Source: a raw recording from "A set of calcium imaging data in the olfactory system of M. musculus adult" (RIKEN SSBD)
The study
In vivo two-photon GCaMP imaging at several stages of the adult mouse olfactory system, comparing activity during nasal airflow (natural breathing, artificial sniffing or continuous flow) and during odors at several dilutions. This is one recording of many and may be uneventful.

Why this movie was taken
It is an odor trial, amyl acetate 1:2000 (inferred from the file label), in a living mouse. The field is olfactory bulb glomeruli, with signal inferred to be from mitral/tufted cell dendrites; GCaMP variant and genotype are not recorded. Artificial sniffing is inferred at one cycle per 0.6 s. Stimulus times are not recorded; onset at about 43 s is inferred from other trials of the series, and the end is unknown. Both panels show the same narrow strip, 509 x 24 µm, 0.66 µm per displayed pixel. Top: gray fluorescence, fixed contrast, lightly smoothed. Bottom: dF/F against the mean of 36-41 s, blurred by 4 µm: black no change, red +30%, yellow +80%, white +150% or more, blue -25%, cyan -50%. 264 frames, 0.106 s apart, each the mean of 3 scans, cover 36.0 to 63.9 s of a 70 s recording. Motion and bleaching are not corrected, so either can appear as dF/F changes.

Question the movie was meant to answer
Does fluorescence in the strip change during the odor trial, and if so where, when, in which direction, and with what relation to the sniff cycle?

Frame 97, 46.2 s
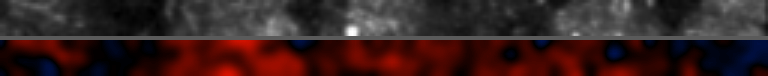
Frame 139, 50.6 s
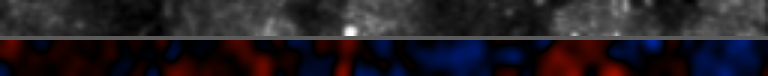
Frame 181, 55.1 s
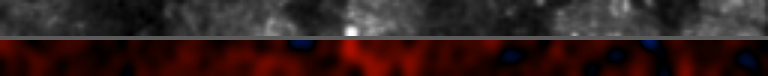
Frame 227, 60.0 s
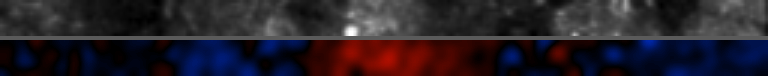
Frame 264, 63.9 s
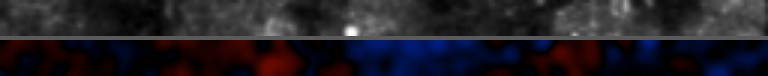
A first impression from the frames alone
Abrupt depression of the burst glomerulus about 12 s after its burst. From 55.2 s the whole glomerulus drops below baseline, averaging about -14% for nearly 3 s with a reduced sniff ripple, then recovers in steps. The kymograph shows a sharp start and a slower end, long after the brief burst had finished. Calcium therefore falls below the pre-odor level although little excitation seemed left to remove. The notes report a similar drop at about 56 s in the raised-airflow recording, which points to the end of the stimulus. Inference: offset-driven inhibition, or a hidden balance of continuing drive and inhibition that is broken when the stimulus ends.

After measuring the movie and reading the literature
Glomerulus dips below baseline as odor probably ends
In one recording, one smell-processing unit of a mouse's brain surged when an odor probably arrived, settled near its resting level, then fell abruptly below it for about three seconds some 12 seconds later, probably when the odor ended.

What is seen. In one amyl acetate trial, the glomerulus that burst at about 43.5 s falls within about 0.2 s of 55.05 s to below its pre-odor level, stays down nearly 3 s and recovers by about 59 s. The color panel gives -14% and the gray panel -24%. The step, -24.7 points, is twice the largest fall elsewhere outside the burst. Of six glomerular regions, only this one falls deeply; a second has a smaller step, ending at -1.8%. The sniff ripple halves at the same moment in all four quadrants.

Could processing make it? The strip is a display movie: three-scan means, blurred dF/F, gamma and a contrast floor. Floor and unsubtracted offset alter the percentage, which is why the two panels disagree, but cannot create a sudden step in one glomerulus. Frame averaging blurs onset by about 0.1 s. Motion is too small: 0.26 um across the step, when 4 um would give under 5%. A local focus change lacks a reference channel.

What is untested. Valve times, odor duration, a blank, repeats and any drug are missing, so offset and mechanism are inferred. Timing is the main support: in the airflow recording of the same field, three of six regions fall at 55-56 s, also about 12 s after onset. Fitted times differ by about 0.35 s and recovery is slower there. An airflow change alone is unlikely in the odor trial, since the glomerulus most clearly driven by flow barely reacts.

Was drive still present before the drop? Partly supported. The ripple exceeds its pre-odor range in 7 of 7 bins of 1.2 s, but in 8 of 15 single-sniff bins; just before the drop it is about 20% up, and the larger rise came while the mean was also raised. Other regions show partial increases, and the flow trial shows 4 of 7. So 'little excitation remained' is doubtful, yet a hidden balance is only a hint. A neighbour with a larger sustained response undershot less, which one pair of glomeruli cannot turn into a rule. Sensory adaptation, output-cell adaptation and lasting inhibition all fit.

What is known. Suppression of mitral/tufted glomeruli after odor offset is reported in awake mice (PMC13066794, opened), and loss of excitatory drive accompanies output suppression (PMC8059884, opened). What remains is one example with sniff resolution, in which mean and ripple fall together. Imaging sensory terminals, varying duration and blocking GABA receptors would separate the causes. I score it as a real but ordinary case.

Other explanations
1. Motion or focus: about 5%. For: G5 texture correlation 0.92-0.95 from 45 to 52 s, and its top-right quadrant sat at -2 to -9% before the drop and -13% late. Against: shift too small, all four quadrants fall, neighbours nearly unchanged.
2. Airflow or valve change at offset: about 15%. For: the flow trial falls at the same time; G2 and G6 also dip slightly in the odor trial. Against: G6, +71% on and -12 to -20% off with flow, shows -3.6% on and a -5.3 step (no larger than its other falls, -5.7) in the odor trial.
3. Spontaneous fluctuation: about 5%. For: G1, G3 and G4 fluctuate as much at other times. Against: G5's step is twice its other falls.
4. Inhibition locked to onset with 12 s delay: about 5%. Formally open, because only one duration exists. Against: about 0.2 s fall time.
5. Inhibition from a neighbour: G4 rises at about 56 s, but it fluctuates throughout, so no link is claimed.

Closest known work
PMC13066794 (opened, passages) is nearest: two-photon imaging of mitral/tufted dendrites in awake Thy1-GCaMP6f mice, 5 s odors. Same: glomerular activity after odor offset is anticorrelated with the odor response, with suppression after offset; authors weigh inhibition and adaptation. Differs: awake, shorter odors, population vectors, no airflow trial, no within-sniff ripple in passages read. Left as new here: only the sniff ripple shrinking with the mean, in one glomerulus.
PMC8059884 (opened, passages): output suppression usually accompanies reduced glutamate drive, possibly sensory adaptation; during odor rather than after.
PMC3578271 (opened, passages): juxtaglomerular calcium increases at odor offset, latency following odor duration.
PMC6397952 (opened, passages): mitral/tufted spikes signalling concentration decrements.
PMC8369031 (opened, passages): review of adaptation.
PMC3027679 (opened, passages): flow rate reshapes bulb responses.
PMC8127944 (opened, passages): plume imaging; offset excluded from its analysis.
PMC3761593 (odor afterimage): not in the open collection, title only.

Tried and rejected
Motion and focus. Bleaching: too sharp, and it recovers. Change of sniff rate: 0.60 s throughout. Common dimming: adjacent gap and landmark nearly unchanged. Saturation: 0.05% of gray pixels. My first draft said the ripple was about 40% larger under a flat mean until the drop: withdrawn, since it is about 20% in the last bins and the mean was not flat earlier. It also said four flow-trial regions fall at offset: corrected to 3 of 6, because G4 falls as much at other times.

